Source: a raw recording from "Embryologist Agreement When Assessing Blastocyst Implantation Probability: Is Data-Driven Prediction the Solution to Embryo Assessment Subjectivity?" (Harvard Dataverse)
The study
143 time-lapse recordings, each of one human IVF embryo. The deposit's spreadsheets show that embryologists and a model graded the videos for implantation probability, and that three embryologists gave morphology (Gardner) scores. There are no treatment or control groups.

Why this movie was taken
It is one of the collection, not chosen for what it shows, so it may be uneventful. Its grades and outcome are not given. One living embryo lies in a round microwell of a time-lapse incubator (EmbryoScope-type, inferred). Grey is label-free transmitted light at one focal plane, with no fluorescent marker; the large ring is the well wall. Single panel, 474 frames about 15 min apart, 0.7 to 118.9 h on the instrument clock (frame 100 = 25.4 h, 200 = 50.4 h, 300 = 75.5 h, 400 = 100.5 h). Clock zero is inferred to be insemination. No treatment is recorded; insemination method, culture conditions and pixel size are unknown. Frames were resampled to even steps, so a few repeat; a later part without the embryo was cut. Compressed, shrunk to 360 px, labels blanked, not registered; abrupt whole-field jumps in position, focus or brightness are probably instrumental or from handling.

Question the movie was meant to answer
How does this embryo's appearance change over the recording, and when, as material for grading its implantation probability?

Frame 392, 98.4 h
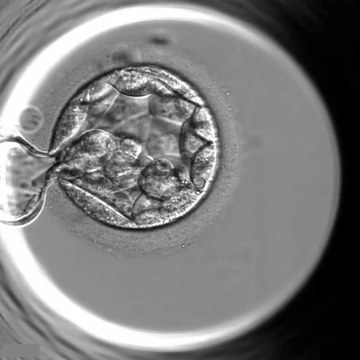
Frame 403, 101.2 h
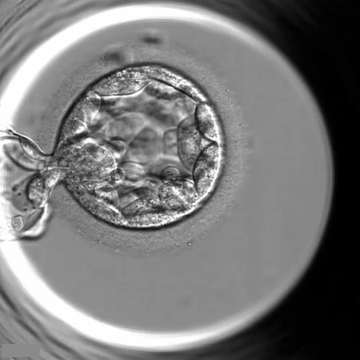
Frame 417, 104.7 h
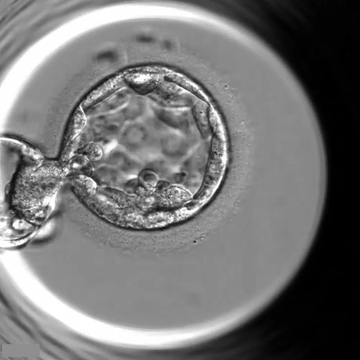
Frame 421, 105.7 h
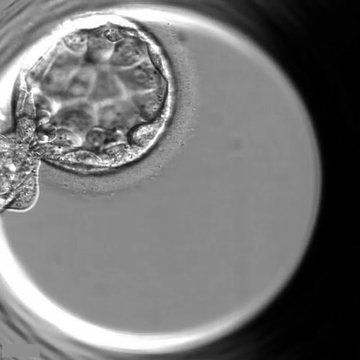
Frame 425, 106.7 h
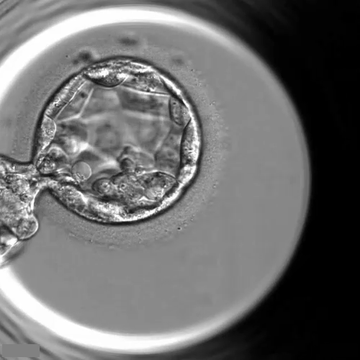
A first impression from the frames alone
Loose cells gather at the neck, compact, and pass through a narrow hole in about an hour into a slack sac. Seen: loose cells reach the neck at 98.4 h, form a compact mass beside it by 100.2 to 101.2 h, make an hourglass at 101.7 h and lie mostly outside by 102.4 h. The receiving sac is crumpled, while the zona compartment is taut. Inference: flow and a pressure difference may first draw loose inner cells to the opening, then push the cohesive mass through as a soft body. If so, an artificial hole could decide where the inner cell mass ends up.

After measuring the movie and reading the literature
Inner cell mass squeezes out through zona hole
In one human IVF embryo whose shell had been opened on day 3, the cell cluster that probably makes the fetus lodged at the hole, crept toward it for about two hours, and then moved out quickly at about the time the part already outside crumpled.

What cannot be said comes first. This is one passage in one opened embryo. No other movie available had a comparable opening (0 of 3), no lineage was stained and no pressure measured, so the cause and any general effect of holes are untested.

A human blastocyst normally escapes its shell by stretching and thinning it. This one had a ready-made exit: between 68.2 and 68.4 h a straight-sided slot appears in the zona, most likely a laser cut (inferred). From about 94.4 h trophectoderm bulges through it and inflates into a thin-walled sac, giving the figure-of-eight shape well known from assisted hatching.

The reported event is real. As the sac swells, the loose cells inside shift toward the hole, at 1.4-4.8 px per frame against 0.6 or less at the far wall. They smooth into a compact mass (contrast 33 to about 24-26, far sector little changed). From about 101.2 h its trailing edge advances 4-5 px per frame, it forms an hourglass, and by 102.2-102.7 h little remains inside. The well is steady and no frames repeat. A single focal plane could exaggerate the smoothing, but not the passage.

Two corrections matter. The receiving sac was not slack beforehand: it was smooth and distended until about 100.8 h, buckled at 101.0 h and shrank by 101.7 h. And the mass did not simply wait: a tracked patch crept outward about 1.2 px per frame for the ten frames before the buckle, then sped up (low match scores). Sac collapse may have eased the passage but did not start the movement. Lining cells inside the zona also rounded up at the same moment, so the zona part cannot be called taut; its unchanged radius shows only that it stayed filled. Of two sac collapses, one went with passage; at the other no mass was at the hole.

Identity is inferred. A compact ball, the best inner cell mass candidate, is later seen in the sac, but the sac is partly off frame in between, and another granular clump stays on the zona wall.

The kind of event is known. A review describes a human inner cell mass filmed passing through a hatching hole, a day-3 drilling study says it may pass early or be trapped, and mouse work proposes flow from inside to outside with outer collapse. After day-4 drilling, 295 of 560 transferred blastocysts still had it inside and 37 had it herniating or outside, so a hole does not generally decide its position. What remains new is the order of events in one embryo.

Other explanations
1. The mass is thick trophectoderm, a mixed plug, or part of a divided ICM (about 25%). For: a second granular clump stays on the zona wall in frames 412-450. Against: the ball in the sac is the most compact, ICM-like body seen.

2. The smoothing is ordinary ICM maturation unrelated to the neck (about 65%). Clustering also occurs in unopened CHNM_457; nothing shows that flow caused it.

3. The ICM lay on that side by chance (about 40%). For: the cluster was central to lower-left before the sac inflated. Against: flow toward the hole at frames 386-390 exceeds the far-wall flow.

4. The mass's own steady advance, not the sac collapse, drove passage, or the moving mass crumpled the sac (about 45%, raised after). For: creep of about 1.2 px/frame from frames 392-402. Against: the fastest movement follows the buckle.

5. A contraction of the whole embryo, relaxing sac and inner lining together (about 30%). For: upper-left lining rounds up at 402-403. Against: zona radius unchanged.

6. Crawling, or the sac pulling on the well wall (about 15%). Cannot be tested without force data.

7. Handling or a splice (under 2%): stable well, distinct frames.

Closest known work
Nearest: PMC11532623 (opened at passages), a twinning review. It describes a human time-lapse case (Sutherland 2019, not opened) in which an ICM near the hatching point passed through the hole of an 8-shaped blastocyst and divided. Same: filmed human ICM passage. Different: here most of the mass ends outside as one ball, and no split is proven.

PMC5760060 (opened): human blastocysts with 25-30 um day-3 laser holes; trophectoderm herniates as the blastocoel expands, and the ICM may be trapped or pass early. Same: procedure and geometry. Different: static day-6 morphology.

PMC5383253 (opened): mouse time-lapse; frequent collapse of the outside blastocyst, ICM stuck opposite the hole after it, and proposed water flow from inside to outside. Same: outside collapse and the flow idea. Different: mouse; the passages I read do not report collapse around the moment of ICM passage.

PMC13025827 (opened): human day-4 drilling, 560 transferred blastocysts; ICM inside 295, adjacent 201, herniating or on top 21, outside to the side 16. Same: ICM herniation as a known class. Different: endpoints only.

PMC4682972 (opened at passages): mouse 8-shaped hatching and ICM splitting.

Left as new: only the frame-by-frame order in one embryo.

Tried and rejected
Could not be run: other opened embryos against unopened ones, pressure or volume of the sac, lineage staining. Automatic sac area was rejected: the mask leaked into the zona and well wall. Optical flow during passage is outward at about 2-3 px/frame in frames 402-406 but noisy (far wall -0.8 to +1.05), and was already positive in most earlier pairs. Template tracking was kept as a check only: low scores, patch jumps at frames 405-406, and one cap patch that lost the mass at frame 406. The earlier wording "waits, then moves after the sac crumples" was dropped because of it. No micron conversion, because pixel size is not recorded.

Projection or excerpting: one focal plane hides depth, so overlapping cells could look compact and the inside-outside transfer of volume is not measured; the image edge hides part of the sac; resampling to 15 min limits the order to one frame. A focal-plane effect could mimic part of the smoothing, but not the movement of the mass through the neck seen in successive frames.

